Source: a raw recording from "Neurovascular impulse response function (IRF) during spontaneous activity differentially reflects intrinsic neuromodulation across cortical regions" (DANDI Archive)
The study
The authors use widefield imaging of dorsal cortex in awake, head-fixed mice to relate spontaneous population calcium activity, release of neuromodulators and haemoglobin changes, while pupil, whisking and body movement track arousal.

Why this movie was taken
It is one of many resting-state recordings, not chosen for its content; no stimulus is given. Female Thy1-jRGECO1a mouse with GRAB-NE, EEG electrodes and windows over both hemispheres, anterior up (the picture may be rotated or mirrored). Left: neuronal calcium (jRGECO1a). Middle: norepinephrine (GRAB-NE). Right: total haemoglobin (blood volume). All show the same field; brighter is above and darker below each pixel's clip median, so absolute levels are lost. Single cells are not resolved. 54 s, 181 frames, 0.3 s apart; the middle and right panels were sampled every 0.6 s with one frame interpolated between. Fluorescence was corrected for haemoglobin absorption, but vessel artefacts can remain; motion and bleaching were not corrected. Black is outside the mask. Spatial scale not recorded. Pupil diameter (recording median 51% of eye diameter) was about 42% at 0 s, 32-36% from 8 to 24 s, and rose from about 26 s to 64-65% after 40 s.

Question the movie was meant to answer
How do spontaneous calcium, norepinephrine and blood volume vary over space and time, and does their relation depend on arousal state?

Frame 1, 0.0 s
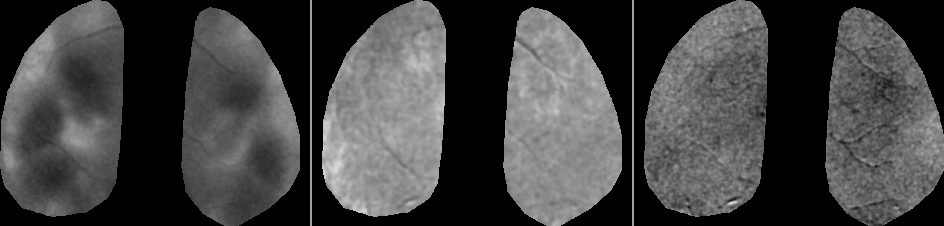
The dorsal cortex is working as a patchwork of partly independent populations, consistent with quiet, fairly low arousal: the pupil is about 42% of eye diameter, below this animal's median of 51%. jRGECO1a, expressed from Thy1 mainly in excitatory pyramidal neurons, reports their pooled spiking and the calcium in their processes, blurred across neighbouring cells. Several regions sit below their own medians, with a more active zone between them. The quiet patches lie in roughly matching anterior-medial and lateral places in both hemispheres, as expected if callosal and shared thalamic input couple them, though the match is imperfect.

Norepinephrine reaches all these areas through widely branching locus coeruleus axons, and GRAB-NE is correspondingly much more even, with slight elevation along one lateral-posterior margin that could be an edge effect. Total haemoglobin reports blood volume, which arterioles set: active neurons, with interneurons and astrocytes, usually dilate them after a second or so, while norepinephrine can constrict them. Here it is grainy and weakly patterned, a little low in one hemisphere near a quiet calcium patch, so one frame cannot establish coupling.

With no stimulus, the test is how these three signals relate as the pupil first narrows, then dilates strongly after 26 s.

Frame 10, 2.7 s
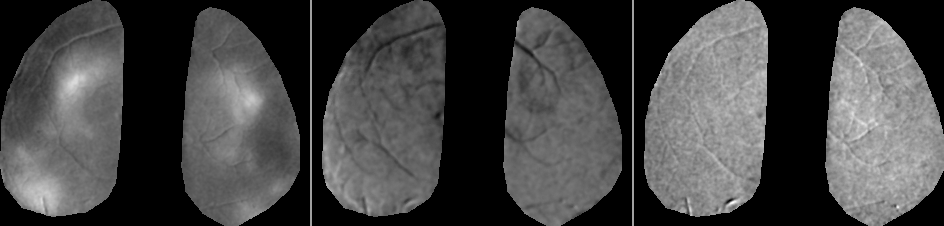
Activity is passing between cortical populations in under a second, so the patchwork seen at the start is a momentary state. Pyramidal populations along the anterior-lateral margin of both hemispheres brightened together by about 0.6-0.9 s while cortex behind them fell quiet; after about 1.2 s activity dropped there and appeared in more posterior and medial patches. By 2.7 s the formerly quiet anterior-medial region is active on both sides, again suggesting callosal or shared thalamic drive, whereas posterior activity is stronger in one hemisphere.

Blood volume rises anteriorly by about 1.8 s, roughly a second after the calcium burst there, then across both hemispheres, as expected if neurons recruited arteriolar dilation. GRAB-NE falls, also first anteriorly. Less norepinephrine would relax vessels and fits the narrowing pupil, but incompletely corrected haemoglobin absorption could produce the same dimming. Sharp vessel edges at 2.4 s probably reflect brain movement, so they are not evidence of dilation.

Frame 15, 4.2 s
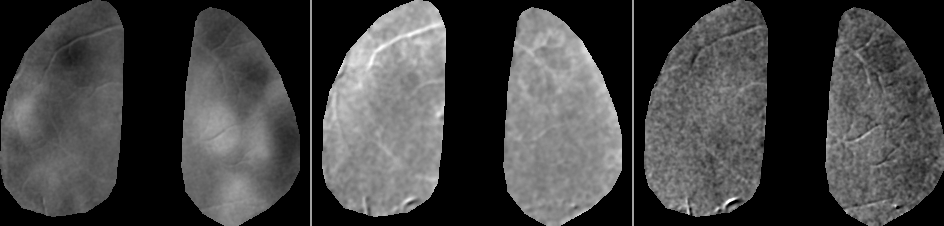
Blood volume peaks at about 3.0 s, most strongly in one hemisphere and along its surface vessels, then falls below its median across both by 4.2 s. This drains too broadly to follow the calcium patches. The posterior population that was active at 2.7-3.0 s gets no clear local rise about a second later, so a shared vascular drive, perhaps vasomotion, is probably acting on top of local coupling.

GRAB-NE does the reverse, lowest at 3.0 s and above median by 4.2 s, recovering laterally before medially. Norepinephrine constricting arterioles could explain this, but the swing shows no clear lag and is sharpest along vessels, which run dark then bright. That strengthens the case for residual haemoglobin absorption, and a norepinephrine rise would not simply match a narrowing pupil.

Pyramidal activity keeps moving: anterior cortex re-brightens at 3.6 s, a lateral population fires at 3.9 s, weaker in the other hemisphere, and by 4.2 s medial and posterior patches there dominate while anterior cortex quiets.

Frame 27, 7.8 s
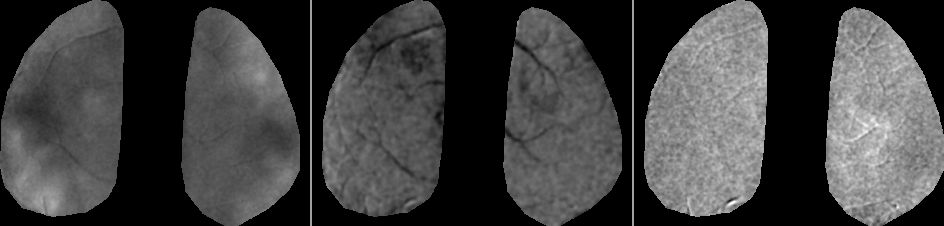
Pyramidal populations in matching places of both hemispheres alternate between firing and silence roughly once a second. Lateral cortex is quiet at 5.4 s, strongly active at 6.0 s and silent again by 6.6 s, just as a small anterior-lateral population bursts on both sides. By 7.2 s activity has moved medially, mainly in one hemisphere, and by 7.8 s it is weak except posterolaterally. This synchrony fits the slow, up-and-down cortical rhythm of low arousal as the pupil narrows, with callosal or thalamic links probably pairing the sides.

Blood volume rises at 5.4-6.0 s in the hemisphere and mid-posterior region where neurons fired at 4.2-4.8 s, the best local coupling so far. Its 7.8 s rise, however, is brain-wide rather than focused where the 6.6 s burst occurred.

Blood volume has now swung up near 3.0, 5.4-6.0 and 7.8 s. This 2-3 s spacing is faster than typical vasomotion (about 0.1 Hz), and the 3.0 and 7.8 s swings each last one to two seconds. A shared systemic drive is likely; body movement, above its recording median at 6-8 s, may contribute, while breathing or heartbeat is possible but not reported here. GRAB-NE, high at 7.2 s, drops almost 3% everywhere one sample later, darkest along vessels, probably faster than norepinephrine clearance and sensor unbinding allow, favouring residual haemoglobin absorption.

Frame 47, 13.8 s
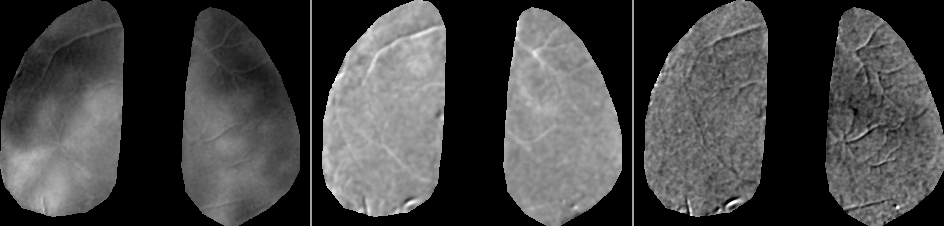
Pyramidal populations now alternate between anterior and posterior cortex in broad swings, fitting slow, low-arousal cortical dynamics with the pupil held at about 32-36%. One hemisphere first fires almost alone, in a lateral burst at 8.4 s and, after a brief silence, in lateral, anterior and posterior patches at 9.0 s. By 10.8 s the other hemisphere's anterior-medial and central cortex is strongly active while posterior cortex is quiet on both sides. By 11.7 s anterior cortex falls quiet bilaterally. A lateral burst at 12.9 s in one hemisphere is joined 0.3 s later by its partner, and by 13.8 s activity is posterior and medial on both sides. Callosal or thalamic links probably align the timing, while local excitability sets the unequal strength.

Blood volume climbs between 9.0 and 9.6 s most in the hemisphere that has just fired, as local coupling predicts. It is low at 10.8 s, peaks at 12.6 s in both hemispheres, most over anterior cortex of the side less active at 10.8 s, and is low again by 13.8 s, so local coupling explains that swing poorly.

GRAB-NE again mirrors blood volume; the same vessels and anterior-medial patches dark at 7.8 and 12.6 s turn bright at 13.8 s, further favouring residual haemoglobin absorption over norepinephrine release.

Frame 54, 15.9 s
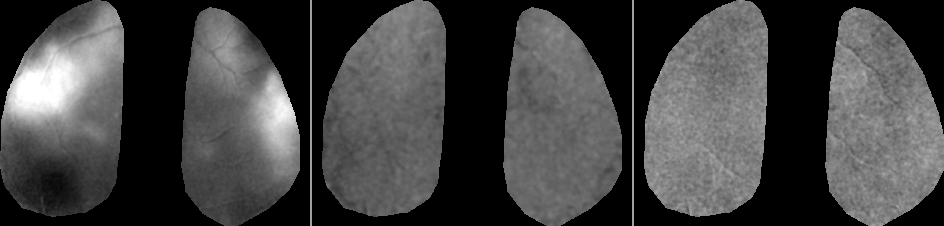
Pyramidal populations in lateral cortex pass from near silence to the strongest burst so far, like a down-to-up switch of the slow rhythm. At 14.4 s anterior and lateral cortex is quiet on both sides; within 0.3 s, by 14.7 s, lateral populations fire on both sides and stay moderately active to 15.3 s. By 15.9 s one hemisphere has a large anterior-lateral burst and the other a narrower lateral one, while posterior cortex is quiet. Shared silence probably left cells ready to fire together, with callosal or thalamic input pairing the sides. Body movement and whisking stay near their recording medians, so nothing points to a movement-driven burst.

Blood volume rises by 15.0 s, posteriorly before anteriorly in both hemispheres. This follows the posterior activity of 13.8 s by about 1.2 s, plausible neurovascular coupling, though one episode proves little. The 15.9 s burst is too recent to explain it.

GRAB-NE declines over about two seconds, also posterior first. Norepinephrine could fall this slowly, but the mirrored pattern still allows residual haemoglobin absorption.

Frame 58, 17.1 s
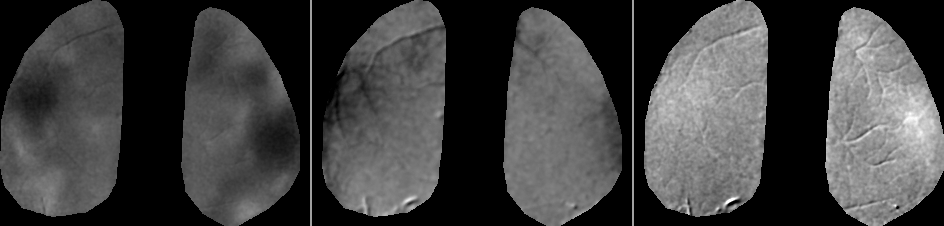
Lateral pyramidal populations fire a second paired burst and then fall silent on both sides, fitting the down phase of the slow low-arousal rhythm. jRGECO1a activity weakens and splits into two patches in one hemisphere at 16.2 s, rebounds laterally and slightly further back in both at 16.5 s, then drops below median by 16.8-17.1 s, deepest where the cells had just fired. Adaptation currents, synaptic depression or inhibition probably end such bursts.

Blood volume gives the clearest local neurovascular coupling yet: it rises over the lateral cortex of both hemispheres from about 16.5 s and is strongest at 17.1 s, roughly a second after the burst. The rise is larger in the hemisphere with the smaller burst, so gain differs or shared vascular drive adds to it. Sharpened vessel edges suggest brain movement.

GRAB-NE dims mainly over the larger burst's anterior-lateral territory, along branching vessels. Such vessel-shaped loss again favours residual haemoglobin absorption over falling norepinephrine, although blood volume is not its simple mirror here.

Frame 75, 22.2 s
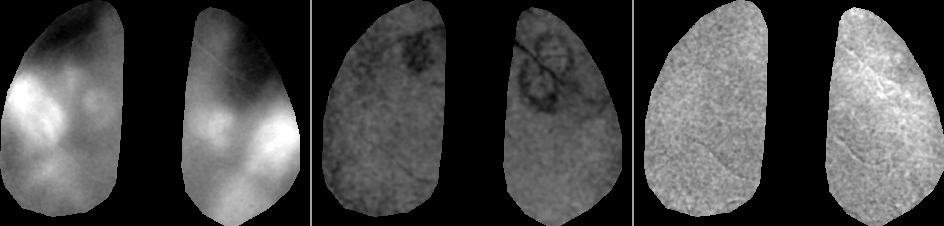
Pyramidal populations trade activity between anterior and lateral cortex in larger swings, fitting the slow low-arousal rhythm at a narrow pupil. A strong lateral burst at 18.3 s in one hemisphere, with central-lateral patches in the other, gives way to lateral silence on both sides by 18.9 s. Lateral populations fire again at 20.1 s, and by 20.4 s anterior-central cortex bursts, much more strongly in one hemisphere. By 21.3 s anterior-lateral cortex is deeply quiet in that hemisphere and below median in the other, and by 22.2 s the lateral populations fire strongly together, with smaller medial patches.

Blood volume gives the best evidence yet for local neurovascular coupling: it starts rising anteriorly by 20.4 s and reaches a plateau from 21.0 s along branching vessels over the hemisphere and region of the larger burst, well under a second after that peak. Arteriolar dilation is the likely cause. By 22.2 s the rise has faded in the anterior-lateral part but persists centrally.

GRAB-NE dims anteriorly on both sides, along vessels and in ring-like patches. This suggests mainly residual haemoglobin absorption, but its persistence where blood volume is barely raised leaves local norepinephrine decline or another artefact possible.

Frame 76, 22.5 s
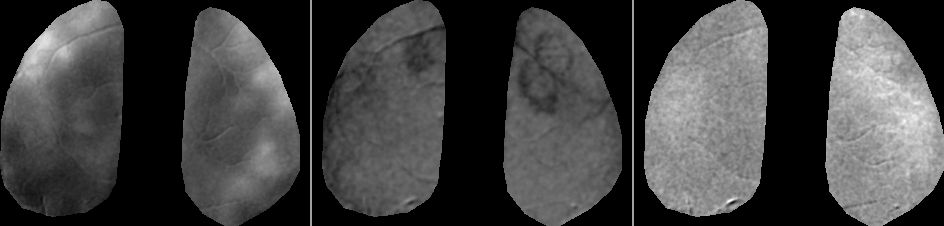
Pyramidal activity switches territory within 0.3 s without any recorded movement to explain it. The paired lateral burst of 22.2 s collapses: in one hemisphere those populations fall to about median or below, while in the other weaker lateral and posterolateral patches persist. The anterior-lateral populations that were deeply quiet recover on both sides, most strongly at the margin of the hemisphere whose lateral burst collapsed. Such a reversal fits the alternating low-arousal rhythm, with adaptation or inhibition probably ending one population's turn as a rested one begins. Body movement and whisking at 22-24 s are slightly below their recording medians and vessel edges do not sharpen, so neither brain displacement nor sensory input from a twitch is needed.

Blood volume starts rising over lateral cortex in both hemispheres, roughly where neurons just fired. This could be early arteriolar dilation, although 0.3 s is short and this frame is interpolated with the next sample.

GRAB-NE keeps its anterior ring-like dimming with no broad rise, so there is no sign yet of a noradrenergic surge before the pupil dilates.

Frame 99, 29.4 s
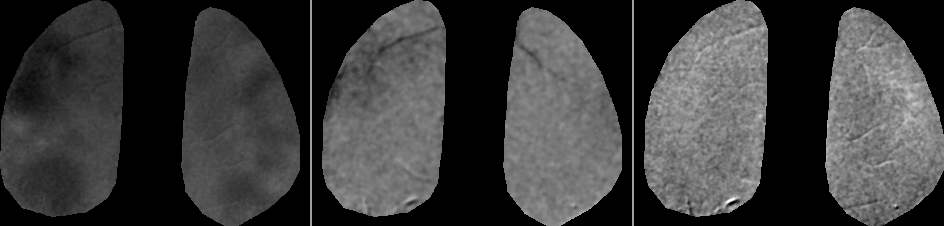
Cortical activity sinks to its lowest average as the pupil begins to dilate from about 26 s, but the slow paired rhythm has not gone. Anterior-lateral pyramidal populations still burst as a bilateral pair at 23.7 s, with a posterolateral patch in one hemisphere. Activity then shifts to the lateral margins by 25.8 s and to lateral patches on both sides at 27.0 s. A smaller lateral pair fires at 28.5 s, and by 29.4 s jRGECO1a is low and nearly even. Early arousal could be disrupting the shared up and down states, or this may be one more shared lull.

GRAB-NE is lowest at about 24 s, with the anterior and lateral cortex dimmest, then climbs about 2% in both hemispheres by 29.4 s as the ring-like patches fade. Blood volume falls only slightly over the same time, so this slow recovery is the first plausible noradrenergic rise, though fading residual absorption probably adds to it and sharp vessel edges at 28.2 s suggest brain movement.

Blood volume stays raised anterolaterally in one hemisphere through 27.0 s, then flattens, as expected if weaker neuronal bursts, or norepinephrine, reduce dilation.

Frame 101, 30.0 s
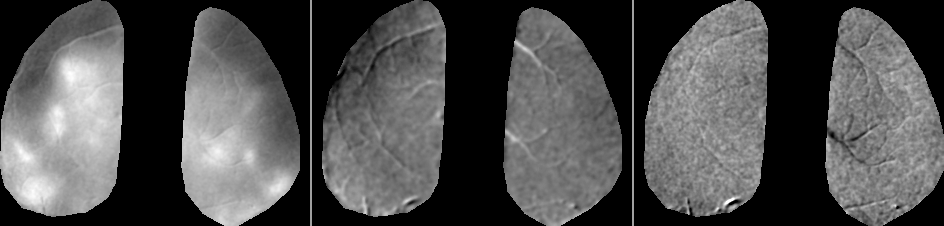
Pyramidal populations across medial and posterior cortex switch on almost together, the most widespread activation so far, probably an arousal-related burst as the pupil dilates to about 48%. jRGECO1a first rises at 29.7 s in small anterior-lateral patches on both sides and along one lateral margin. By 30.0 s it is high through medial and posterior cortex of both hemispheres, stronger in one, with paired posterolateral hot spots, while anterior-lateral cortex stays comparatively quiet. Shared thalamic or neuromodulatory drive could recruit so much cortex at once; whisking and body movement are only slightly above their recording medians, so a large movement is unlikely to be the source. Vessel edges sharpen in all three signals, suggesting slight brain motion, but that cannot easily explain such broad brightening.

GRAB-NE shows no matching broad rise; mainly its vessels flip from dark to bright, probably displacement. Blood volume also lacks a broad rise, as expected before dilation can follow.

Coming straight after the low, even calcium of 29.4 s, the burst makes that quiet look like a brief shared lull rather than lasting desynchronisation.

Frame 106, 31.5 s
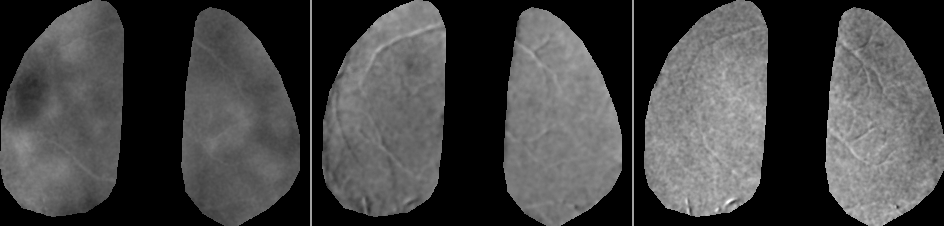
The pyramidal populations end their widespread burst within about a second, so its drive was transient. Medial activity falls first, nearly to median by 30.6 s; posterolateral patches outlast it, as does an anterior-central patch in one hemisphere, which brightens slightly at 30.9 s. jRGECO1a's own decay probably stretches this fall. By 31.5 s most cortex on both sides is low, and one lateral population, left out of the burst, is deeply quiet. This regional silence weakens the idea that the dilating pupil has already abolished slow cortical dynamics.

Blood volume rises across both hemispheres by 30.6 s and is fading by 31.5 s. The burst could contribute, but the rise also covers the quiet anterior-lateral cortex and comes early, so a shared vascular or respiratory influence is likely.

GRAB-NE dims as blood volume rises, and the anterior ring-like patches return, then fade by 31.5 s as the signal recovers broadly. Such rapid reversal suggests residual absorption; a small noradrenergic rise may be starting, but the last frame is probably interpolated.

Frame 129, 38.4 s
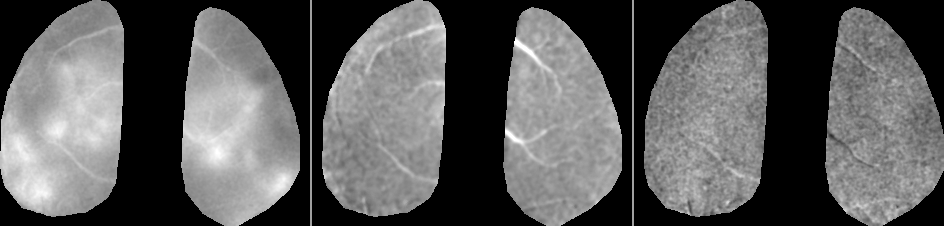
The pyramidal populations repeat the widespread burst while the pupil dilates, so the 30.0 s event was not isolated. A paired lateral burst at 32.1-32.4 s is followed by low activity at 32.7 s, deepest anteriorly, and recovery in paired posterolateral patches by 33.9 s. By 34.8 s one hemisphere fires strongly from anterior-central to posterolateral cortex, and the other mainly medially and posteriorly. Medial cortex is quiet bilaterally at 36.0 s, then joins another broad medial-posterior burst at 38.4 s. Silence between bursts means slow, shared dynamics persist; rising arousal may be recruiting larger areas, and body movement and whisking are now clearly above their recording medians.

Blood volume is low at 36.0 s, about 1.2 s after the burst, and high across both hemispheres at 37.2 s. Delayed dilation could contribute, but brain-wide vascular drive is likelier.

GRAB-NE falls sharply at 33.9 and 37.2 s as blood volume rises, vessels and anterior patches included, favouring residual haemoglobin absorption there. Mirroring is not the whole signal, however: GRAB-NE is already 1.5% above median at 35.4 s, when blood volume is near its own median, and reaches about 2.3% at 36.6 s, its highest so far. Norepinephrine has therefore probably begun to rise with the pupil.

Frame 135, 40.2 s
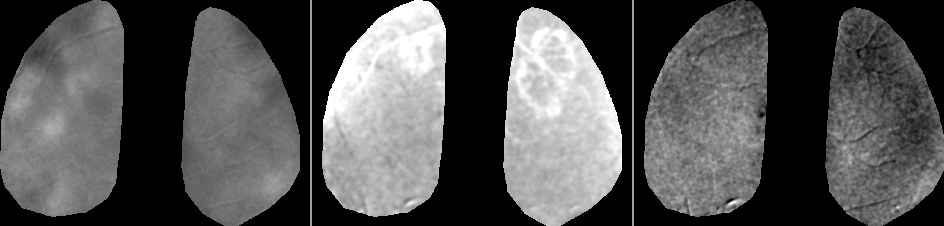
Cortical norepinephrine probably climbs further, to its highest level so far, as the pupil nears full dilation. GRAB-NE rises from about 1.3% above median at 38.4 s to 3.1% by 40.2 s in both hemispheres, most anterolaterally and least posteriorly. Blood volume explains only part: at 39.0 s it is at its median while GRAB-NE is 1.6% up, and by 40.2 s the two hemispheres have risen equally although blood volume is three times lower in one. The bright anterior rings still allow some residual absorption.

It follows the strongest pyramidal burst so far: at 38.7 s medial-central cortex fires intensely, more in one hemisphere, with lateral cortex joining less strongly. jRGECO1a falls to about half by 39.6 s and to about 2% above median by 40.2 s, lasting longest in small lateral patches. Body movement and whisking are raised, so a movement-linked arousal event could drive cortex and locus coeruleus together; noradrenergic axons become active with movement and pupil dilation in other mice (PMC10238096).

Blood volume falls anterolaterally, mostly in the less active hemisphere, and the larger burst gains only a faint medial rise. Noradrenergic constriction could be opposing local dilation, but a shared vascular drive could do the same.

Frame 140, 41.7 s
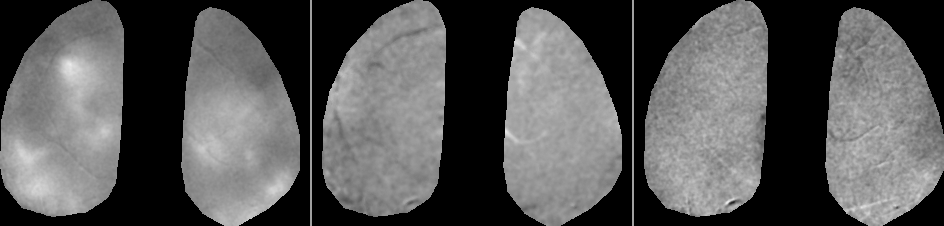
Cortical norepinephrine, if the surge was real, subsides only partly: GRAB-NE holds near 3% above median until 40.8 s, then falls to about 1% by 41.4-41.7 s in both hemispheres, still above median while the pupil stays wide. Reuptake may be clearing transmitter after a locus coeruleus burst, but the anterior rings fade and an anterior vessel flips from bright to dark as blood volume recovers, so residual haemoglobin absorption contributes. Yet GRAB-NE falls further in the hemisphere whose blood volume changes less, and it stays raised when blood volume is already above its own median, which simple mirroring does not explain.

Blood volume is lowest anterolaterally in the other hemisphere at 40.5-40.8 s, then recovers. Noradrenergic constriction could wear off this way, but the absence of a clear lag weakens that case.

Pyramidal populations resume broad bursting: small patches at 40.8 s grow by 41.4 s into paired posterolateral and medial activity, with an anterior-central hot spot in one hemisphere, while the anterior margins stay weaker. Synchronous bursts therefore persist at high arousal; this one is too recent to explain the blood-volume recovery.

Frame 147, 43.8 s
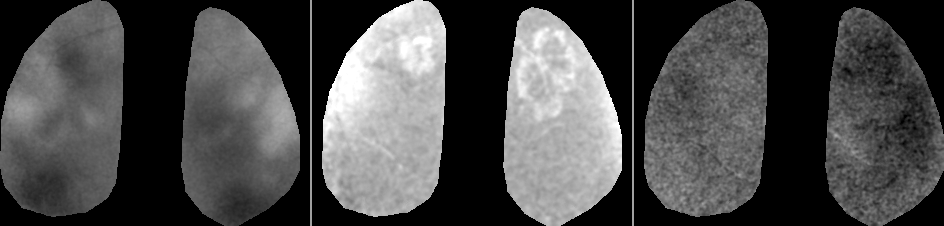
Cortex probably receives another norepinephrine rise, comparable with the last, as the pupil stays wide, again on the heels of a pyramidal burst. The anterior-central population of one hemisphere spreads its activity medially and peaks at 42.3 s, while the other hemisphere is more weakly active. jRGECO1a falls by 43.2 s, and by 43.8 s paired lateral patches fire while posterior cortex is quiet.

GRAB-NE climbs from about 42.6 s, anteriorly and laterally first, starting from a level already above median, and reaches 2.6-2.9% across both hemispheres by 43.8 s, slightly less than at 40.2 s. This burst-then-rise order, about 1.5 s apart, repeats 38.7-40.2 s, as if locus coeruleus firing accompanies each arousal event. The rise is strongest laterally in the hemisphere whose blood volume drops less, and it outlasts the sharp vessel edges, so neither mirroring nor motion fully explains it, though the anterior rings still suggest residual absorption.

Blood volume falls after 42.0 s, even over the burst territory, where local coupling predicts a rise. Noradrenergic constriction could override dilation, but the fall begins no later than the GRAB-NE rise, so a shared vascular drive remains possible.

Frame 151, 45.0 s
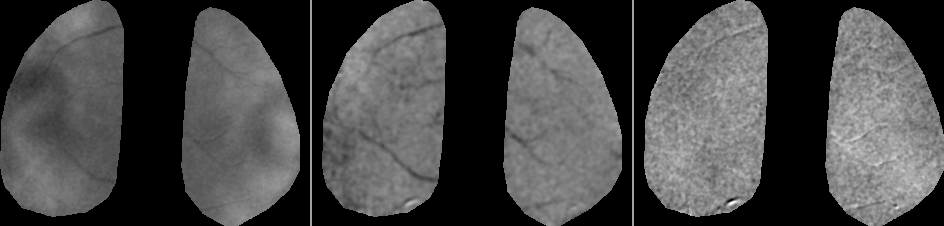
Norepinephrine, if this rise was real, ends abruptly: GRAB-NE stays high until 44.4 s, losing only its lateral excess, then falls by about 2.7% to median in both hemispheres by 45.0 s while the pupil stays wide. Reuptake could end a short locus coeruleus burst, but losing most of the signal and the anterior rings in 0.6 s is fast for clearance and sensor unbinding, so residual haemoglobin absorption or motion probably contributes. Simple mirroring still fails before 44.4 s, when blood volume recovers strongly in one hemisphere with little GRAB-NE change there.

Blood volume rises across both hemispheres by 45.0 s. Relief of noradrenergic constriction could allow this, but recovery begins before the main GRAB-NE fall, and its breadth suggests shared vascular drive.

The paired lateral pyramidal burst shifts posteriorly in one hemisphere at 44.1 s as anterior-lateral cortex falls silent on both sides. By 44.4 s activity is broadly low, deepest laterally, then returns posterolaterally by 45.0 s. Sharp vessel edges, clearest in GRAB-NE at 44.4 s, suggest slight movement.

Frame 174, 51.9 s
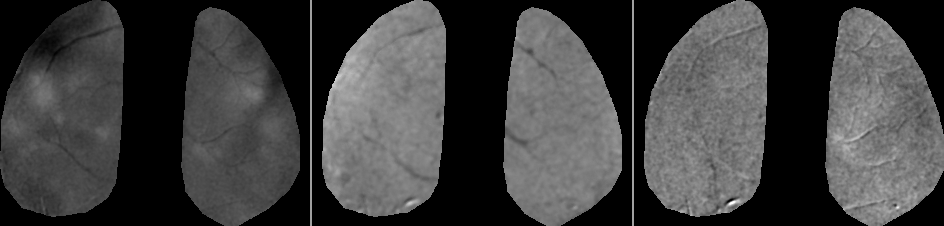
Cortical norepinephrine probably drifts down from its peak while the pupil stays wide, with smaller rises on top. GRAB-NE reaches about 2% at 46.2 s, strongest anterior-laterally in one hemisphere but below its 40.2 and 43.8 s peaks. Blood volume is low on both sides and the GRAB-NE vessels brighten, so residual haemoglobin absorption inflates this rise. Yet GRAB-NE is still over 1% at 47.4 s, when blood volume has fully recovered, leaving room for a slower noradrenergic component. It falls below median at 49.5-49.8 s, near displaced vessel edges that indicate brain motion, and rises to about 1.4% at 51.0 s as blood volume falls again. Body movement is back near its recording median. In other mice noradrenergic axons respond transiently while sustained wide pupils go with cholinergic activity (PMC5105162), which would fit this decline.

Pyramidal populations still burst at high arousal: one hemisphere fires anterior-laterally at 46.2 s, lateral populations on both sides at 48.6 s, and medial and posterior cortex broadly at 49.5 s. By 51.9 s only small paired patches remain, while the anterior-lateral margins are quiet. No broad burst is evident before the 46.2 s rise, so bursts do not always precede GRAB-NE.

Blood volume at 49.5 s rises more in the hemisphere with the weaker 48.6 s burst, favouring shared vascular drive over local coupling.

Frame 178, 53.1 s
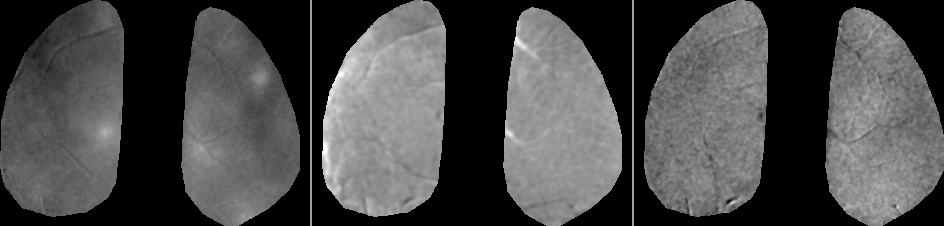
Anterior-lateral pyramidal populations go from silence to a brief paired burst and back within about a second, so the alternating bilateral rhythm survives at a wide pupil. jRGECO1a recovers along the anterior margins at 52.2 s, flares on both sides at 52.5 s, larger in one hemisphere, and collapses by 52.8 s. By 53.1 s the larger burst's territory is low again, while medial-posterior patches fire in both hemispheres and a small lateral population fires in one. Callosal or thalamic input probably pairs the sides, and adaptation or inhibition may end the burst; a movement-related trigger is plausible, because average body movement for 52-54 s is the clip's highest.

GRAB-NE brightens broadly at 53.1 s, perhaps starting another norepinephrine rise. However, this frame is interpolated, and in one hemisphere vessels flip from dark to bright as their blood-volume signal flips the other way, favouring residual absorption or motion.

Blood volume falls mainly in that hemisphere, with no local rise over the burst, but 0.6 s is too soon to judge neurovascular coupling.

